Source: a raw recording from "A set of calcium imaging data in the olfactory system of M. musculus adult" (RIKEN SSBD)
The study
Two-photon GCaMP imaging in living adult mice of olfactory sensory neurons and of mitral/tufted cell dendrites in olfactory bulb glomeruli, under controlled nasal airflow. Series vary airflow rate, odor, dilution, and periodic versus continuous airflow.

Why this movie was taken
It is one trial of many. A tracheotomized mouse receives guaiacol 1:1000 (inferred from the file label) for 12 s, with artificial sniffing at one cycle per 0.6 s (inferred). Mitral/tufted cells (dendrites in glomeruli, inferred) express GCaMP3, brighter when calcium rises. Stimulus times are not recorded; onset near 55 s is inferred from other trials. Both panels show the same 445 x 24 µm strip, 0.66 µm per displayed pixel. Top: gray fluorescence. Bottom: dF/F against the 48-53 s mean, blurred 4 µm: black no change, red +30%, yellow +80%, white +150% or more, blue -25%, cyan -50%. 262 frames, 0.107 s apart, each averaging 3 scans, cover 48.0-75.9 s of 81 s. Motion and bleaching are uncorrected; detector offset is not subtracted.

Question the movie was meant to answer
Does fluorescence in this strip change around the odor period, where and when, and does any change follow the sniff cycle?

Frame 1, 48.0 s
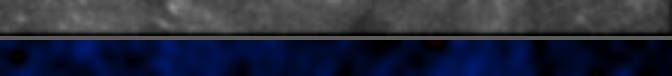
Mitral and tufted cells, the output neurons of the olfactory bulb, send apical dendrites into glomeruli, where each tuft receives glutamate from sensory axons that share one odorant receptor. GCaMP3 in these cells reports calcium, which in such tufts usually enters through voltage-gated channels and NMDA receptors during synaptic drive and spiking. Periglomerular and short-axon cells, unlabelled here, normally shape that drive by inhibition. Because the mouse is tracheotomized, pumped airflow rather than breathing carries air over the epithelium, about every 0.6 s. Guaiacol should arrive near 55 s, testing which glomeruli are driven and whether their calcium follows each sniff.

For now the dendrites are in their pre-odor state. The resting GCaMP3 signal is a nearly continuous neuropil with a few brighter patches, probably dense tufts or dendrites, and darker gaps that may be vessels or glomerular borders; the strip is too narrow to outline glomeruli. Calcium signal sits slightly below the 48-53 s mean along most of the strip, with no focal activation. Such a broad, shallow dip could be the low phase of airflow-driven activity, since sensory neurons also respond to airflow pressure in other work, but slow drift or motion could produce it too; one frame cannot decide.

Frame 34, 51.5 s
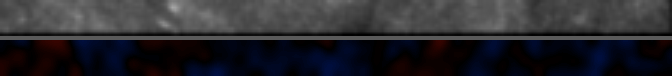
The mitral and tufted cell dendrites are already paced by the airflow before any odor arrives. Their calcium rises and falls together about every 0.60 s, the expected sniff period, with GCaMP3 peaks near 48.3, 49.0, 49.6, 50.1, 50.8 and 51.3 s. The swing is uneven: about 15 percentage points from trough to peak around and beyond the paired bright processes, nearly 20 in the far part of the broad patch, 7 to 9 in the near flank, about 7 in the part of the patch beside the dark gap, and only about 3 in the far flank. The broad dip at 48.0 s was therefore a sniff trough.

Each cycle probably brings a weak glutamate volley from sensory axons, which rhythmic air movement is thought to excite even without odor, partly by mechanosensation (PMC7378796). Pump-driven tissue pulsation is the rival. In-plane shifts at this rhythm are far below 1 µm, and neighbouring territories differ several-fold in swing, which favours synaptic drive; a small focal movement cannot be excluded. No territory holds a lasting rise, so this is resting drive, not an odor response.

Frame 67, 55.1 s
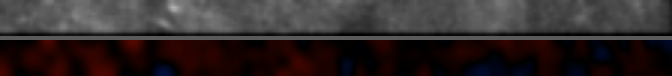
The mitral and tufted dendrites continue their weak, airflow-paced calcium rhythm, with no build-up towards the odor. Since 51.5 s GCaMP3 has peaked near 52.0, 52.6, 53.1, 53.8, 54.4 and 54.95 s, and the whole-cycle mean of every territory stays within about 1% of baseline. The rise at 54.4 s is thus one sniff's peak rather than the start of a guaiacol response, and the dips at 53.5 and 54.7 s are troughs.

The swing keeps its map: about 15 to 18 percentage points around and beyond the paired processes and in the far part of the broad patch, 7 to 8 in the near flank and beside the dark gap, and a few in the far flank. All territories peak within about 30 ms of one another, as expected if one air pulse drives many sensory axons at once. The unequal swings probably reflect glomeruli with different airflow sensitivity, although sniff-paced focal movement could add a common component.

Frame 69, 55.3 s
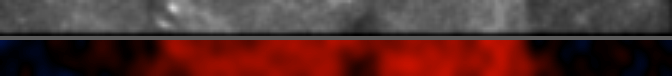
Mitral and tufted cell dendrites now show a fast, spatially bounded calcium rise, the first event here that looks like an odor response. After the sniff trough at 55.2 s, GCaMP3 jumps within about 0.1 s to roughly +20%, from the paired bright processes to the far edge of the broad patch, already above any airflow-paced peak so far. The dark gap between rises less, and both flanks stay near baseline. The two active stretches are about 120 and 100 µm wide, while mouse glomeruli usually measure less than 100 µm across (PMC12686850), so each probably contains one large glomerulus or parts of several.

The sharp borders and unmoved processes make a focal shift unlikely. The rise begins just as the next sniff's upstroke was due, as expected if that sniff carried the first guaiacol to the epithelium: synchronized sensory input would release glutamate onto these tufts and admit calcium through NMDA receptors and voltage-gated channels. One elevated frame cannot show whether it will persist.

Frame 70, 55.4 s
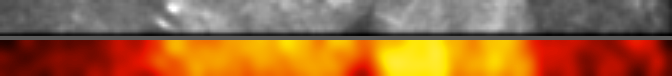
The two driven stretches of mitral and tufted dendrites continue their steep calcium rise, and tufts beyond them now join in. In about 0.1 s GCaMP3 climbs from roughly +20% to about +60% around and beyond the paired processes, and to about +85% in the part of the broad patch beside the dark gap. That subregion, some 50 µm wide, probably holds more strongly driven tufts, although lower resting fluorescence would also raise its dF/F. Since GCaMP3 lags calcium, the underlying influx is probably faster than this climb.

Both flanks, near baseline one frame ago, rise to about +10 to +30%. Toward the near end the rise fades with distance, as out-of-focus light from active neuropil might. The far flank rises across nearly its whole width, which better fits weaker or later recruitment of other glomeruli. The step at the broad patch's far edge persists, so the response is graded between neighbouring territories rather than uniform. The climb is several times larger than any airflow-paced swing before it and has not yet reached a first peak.

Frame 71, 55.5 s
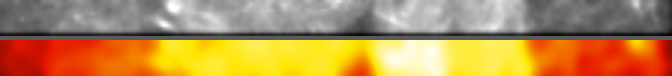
The mitral and tufted tufts are still being driven hard, with no sign yet of a plateau. GCaMP3 gains roughly another 30 percentage points in about 0.1 s, reaching about +80-90% around and beyond the paired processes, while the hotspot beside the dark gap climbs to about +130-150%. The steep climb has lasted about 0.3 s, half a sniff, so it could reflect one volley of sensory input, with indicator lag smoothing the calcium rise.

The near flank roughly doubles to about +30-45%, still fading toward its end. Its signal has grown relative to the driven stretches since 55.3 s, whereas spilled light should rise in step with them; that weakens the out-of-focus explanation and favours later recruitment of its own tufts. In the far flank, a small focus reaches about +70% at a brightening process, probably a dendrite more strongly driven than its neighbours. The dark gap stays lower, keeping the territories distinct.

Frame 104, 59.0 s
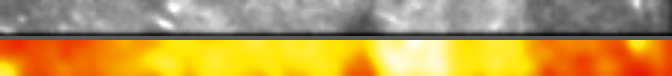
The mitral and tufted dendrites settle into a sustained response made of one calcium pulse per sniff on a raised pedestal. GCaMP3 around the paired processes peaks at about +90% at 55.6 s, drops to +67% by 55.8 s, then climbs to +108% by 56.1 s and keeps pulsing about every 0.6 s. From 56.2 s it swings between about +60 and +100% there and +70 and +110% in the far part of the broad patch; the hotspot falls to about +115% between peaks at or above the +150% display limit. These swings of nearly 40 percentage points are more than twice those driven by airflow alone, so each sniff probably adds an odor-loaded glutamate volley before the previous calcium and indicator signal has decayed.

The pulses are no longer in step. The far patch and hotspot trail the paired-process tufts by about 30 to 45 ms, and near-end tufts by about 160 ms, which suggests different odor latencies or inhibition among glomeruli.

From the first second to 59.0 s the cycle mean falls by 13-15% in the paired-process and far-patch tufts and 20% in the far flank, through adaptation, synaptic depression or inhibition, while the near end barely changes. A small near-end process pulses around +80%.

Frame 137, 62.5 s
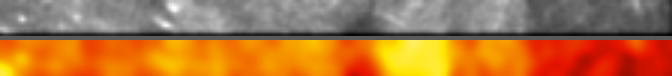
The mitral and tufted dendrites keep receiving one strong volley per sniff while the pedestal beneath the pulses sinks. GCaMP3 swings between about +42 and +81% around the paired processes, +48 and +87% in the far part of the broad patch, +88 and +135% in the hotspot and +32 and +50% in the far flank. In the paired-process and far-patch tufts the swing remains close to 39 percentage points, so what fades is mainly the sustained component. The cycle mean drops from about +68% to +59% there, from +119% to +106% in the hotspot and from +44% to +35% in the far flank.

Sensory-neuron adaptation is a good candidate: after 30 s of odor, habituated glomeruli still responded to direct stimulation of the olfactory nerve (PMC4585128). Growing glomerular inhibition remains possible, and near-saturated indicator may have compressed the earliest pulses.

The near-end tufts depart from this trend. Their mean holds or rises slightly, from +55% to about +60%, which argues against a bleaching-like loss common to all tufts. They pulse too, between about +50 and +67%, but about 150 to 170 ms after the paired-process tufts; separate, later input fits this timing better than tissue movement, which should act on the strip together.

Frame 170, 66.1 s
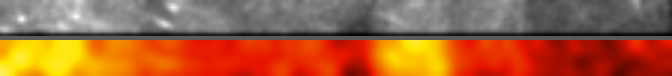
The mitral and tufted dendrites still pulse with every sniff, while their sustained calcium diverges: most territories sag slowly and the near end gains. GCaMP3 swings between about +34 and +72% around the paired processes, +37 and +74% in the far part of the broad patch, +75 and +117% in the hotspot and +24 and +39% in the far flank. The cycle mean loses only about a tenth over this interval in the driven stretches and the hotspot alike, and somewhat more in the far flank; the low values at 66.1 s lie just after a trough. The hotspot therefore shows no special resistance to adaptation, only a stronger drive. The pulses keep their size, so each sniff still delivers its volley.

The near-end tufts climb from a mean of about +67% to +73%, over some 55 µm with a moderate edge, fitting a separate, slowly recruited glomerulus. Their pulses, between about +58 and +78%, come roughly 180 to 195 ms after those of the paired-process tufts, nearly a third of a cycle, so they brighten while their neighbours dim. Later sensory input or inhibition that delays firing could produce this; slow local focal drift could account for the climb but not easily for the delayed pulses.

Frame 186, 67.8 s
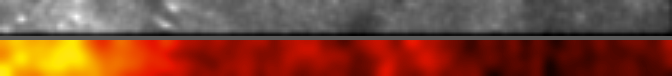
The mitral and tufted dendrites give their last odor-sized pulses and then lose most of their drive. GCaMP3 around the paired processes peaks near +67% at 66.3 and 66.9 s with about +29% between, while the hotspot swings between about +113% and +71% and the far part of the broad patch between +74% and +37%.

After 67.0 s the hotspot decays with a time constant near 0.4 s, without another peak, and the far flank falls likewise; the far part of the broad patch shows only a slight shoulder at 67.5 s. The paired-process territory still gives a full pulse, to about +50%, at 67.5 s. By 67.8 s these regions are near +10 to +25%. This fits guaiacol ending near 67 s, and shows how fast the indicator fades once input stops, so the long response needed a fresh volley at each sniff. The remaining pulse is probably driven by airflow or residual odor.

The near-end tufts still pulse between about +69 and +85%, about 0.2 s behind their neighbours, until 67.1 s. They then stay near +75% without clear pulses, so their sustained calcium outlasts the input that paced it; persistent excitation or local focal drift could explain this.

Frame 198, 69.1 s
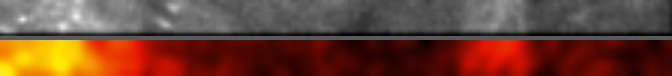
The mitral and tufted dendrites keep their sniff rhythm after the odor, but only two territories still carry it strongly. The paired-process tufts never stop: GCaMP3 peaks near +37% at 68.1 and 68.7 s with about +11% between. The far part of the broad patch, which had missed the 67.5 s cycle and sunk to about +2% at 67.9 s, rejoins abruptly with +49% at 68.2 s and +61% at 68.7-68.8 s, falling to +20% between. Both probably share an airflow-driven volley every 0.6 s, reaching the far part slightly later.

The hotspot, strongest during the odor, declines to about +10% and moves by only a few percentage points per sniff. The broad patch therefore probably contains at least two glomeruli. The far part's missed cycle suggests a brief inhibition at odor offset, followed by release; a momentary gap in sensory drive as the odor clears is equally possible. The territories that pulse now are those that followed airflow most strongly before the odor.

The near-end tufts stay near +60 to +80%, with small, irregular swings that no longer hold a fixed delay, so persistent drive and a local focal shift both remain possible.

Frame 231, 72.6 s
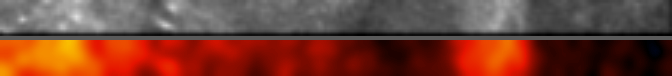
The mitral and tufted dendrites of the paired-process territory and the far part of the broad patch receive a calcium pulse at every sniff, well after the probable end of odor. GCaMP3 swings between about +14 and +43% in the first and +31 and +68% in the second, with peaks near 69.3, 69.9, 70.6, 71.1, 71.7 and 72.4 s. Their cycle means stay level, near +28% and +50%. The far part peaks some 40 ms after the paired-process tufts. The hotspot, at about +6 to +13%, pulses no more than before the odor, and the far flank is near +5%.

Pulsing is strongest exactly where airflow alone was most effective before guaiacol, with about twice the earlier swing and a raised mean. That favours airflow drive left enhanced by the odor. Retained guaiacol would be expected to hold up the odor-preferring hotspot as well, unless the two pulsing glomeruli are much more sensitive to traces. Raised resting calcium could also make GCaMP3 report an unchanged pulse as larger.

The near-end tufts fade from a mean near +65% to about +45-50%, with brief upswings at 69.5 and 72.4 s. This is far slower than indicator decay, so persistent drive is waning or the focus drifts.

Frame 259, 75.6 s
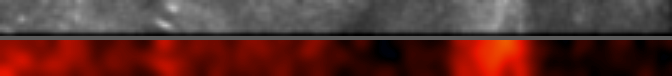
The mitral and tufted dendrites in the paired-process territory and the far part of the broad patch still pulse together once per sniff, while the sustained calcium beneath the pulses begins to sink. GCaMP3 peaks near 73.0, 73.6, 74.2, 74.7 and 75.4 s, swinging between about +10 and +37% in the first and +25 and +60% in the second. Their cycle means slip from about +25% to +21% and from +45% to +39%, but the pulses shrink little, so each air pulse still drives them. The hotspot between them stays near +3 to +10%, which argues against movement of the whole strip.

The paired-process response ends sharply at those processes and at the dark gap, a territory about 130 µm wide; the far part spans about 50 µm. Mouse glomeruli have a median effective diameter near 78 µm and usually stay below 100 µm in any direction (PMC12686850), so the wider one may hold more than one glomerulus with similar timing.

The near-end tufts fade further, from a mean of about +35% to +25%, and reach about +20% by the end, with small, irregular swings. Fading drive, inhibition and local focal drift remain possible.

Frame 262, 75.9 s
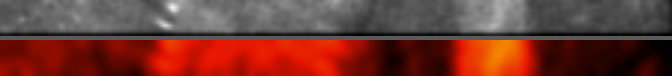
The mitral and tufted dendrites in the paired-process territory and the far part of the broad patch pass through a trough and receive a fresh shared volley. GCaMP3 falls to about +5% and +20% at 75.7 s, then climbs over 0.2 s to about +30% and +47%, still rising. The trough falls where 0.6 s cycles counted from the earlier peaks predict it, so the pulsing is probably still tied to airflow.

The hotspot between them stays near baseline and the processes do not shift, so synaptic input remains a better explanation than movement. Sniff-paced drive in these territories also existed before the odor, at about half this swing and around a lower mean. What guaiacol seems to leave behind, some 8 s after its probable end, is therefore a larger and slightly elevated airflow response rather than a new rhythm. Lasting sensitization, retained odor or a nonlinear indicator working from raised calcium could each contribute.

The near-end tufts have faded to about +15% and do not join this volley. Declining drive, inhibition from active glomeruli or focal drift remain possible.

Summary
Mitral and tufted cells receive sensory-axon glutamate in glomerular tufts; GCaMP3 reports the resulting calcium. From 48 to 55.2 s their tufts already pulsed weakly every 0.60 s, most around the paired processes and in the far part of the broad patch, with no build-up. At 55.3 s, near the inferred guaiacol onset, calcium rose abruptly in two stretches either side of a dark gap. Both flanks joined by 55.4 s, and by 56.1 s the driven stretches reached about +110-120% and a hotspot beside the gap at least +150%. For about 12 s each sniff added a pulse on a raised pedestal. In most territories the pedestal sank while the pulses kept their size, perhaps through receptor adaptation or inhibition. Near-end tufts instead strengthened, to a mean near +75%, and pulsed later than the rest. The hotspot and far flank collapsed after 67.0 s, fitting odor offset. The paired-process territory pulsed on, the far part of the broad patch rejoined at 68.2 s after missing a cycle, and both were still pulsing at 75.9 s. Near-end tufts faded over several seconds.

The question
Yes, with limits. Fluorescence jumps across both central stretches at 55.3 s, spreads by 55.4 s, persists to 67 s and falls in most of the strip by 67.8 s. Without recorded stimulus times or a no-odor trial, guaiacol is the likely but unproven cause. The change also follows a steady 0.60 s rhythm before, during and after the odor. Around the paired processes the swing is about 15 percentage points before the odor, nearly 40 during it and about 28 after; in the hotspot it is about 7, then over 40, then 7 again. The rhythm matches the inferred sniff period, but no airflow trace confirms the link. In-plane movement at this rhythm is far below 1 µm; small focal movement cannot be excluded.

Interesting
First, guaiacol changes when tufts peak within a sniff. Before the odor all territories peak within about 30 ms; during it the far patch and hotspot trail the paired-process tufts by about 35 and 50 ms, and near-end tufts by about 170 ms. The near-end delay is too large to share one movement, and it suggests that odor identity is partly written in sniff timing. I am confident of the delays, unsure whether they arise in sensory axons or through inhibition. Sensory-axon imaging, other odors and blocking GABA receptors would tell.

Second, after the odor pulsing is strongest exactly where airflow alone was effective before, at about twice the swing and around a raised mean, while the odor-preferring hotspot returns to its weak airflow rhythm. Lasting sensitization to airflow, trace guaiacol, or a nonlinear indicator starting from raised calcium could explain this. I am fairly sure of the pattern, unsure of the cause. Clean-air trials, paused airflow after odor and a more linear indicator would separate these.

Third, near-end tufts gain as others weaken and outlast the odor, losing their regular pacing. Slow excitation or release from inhibition is possible, but local focal drift is a serious rival for the slow part, so confidence is low. Repeat trials with a calcium-insensitive marker and motion correction would decide.

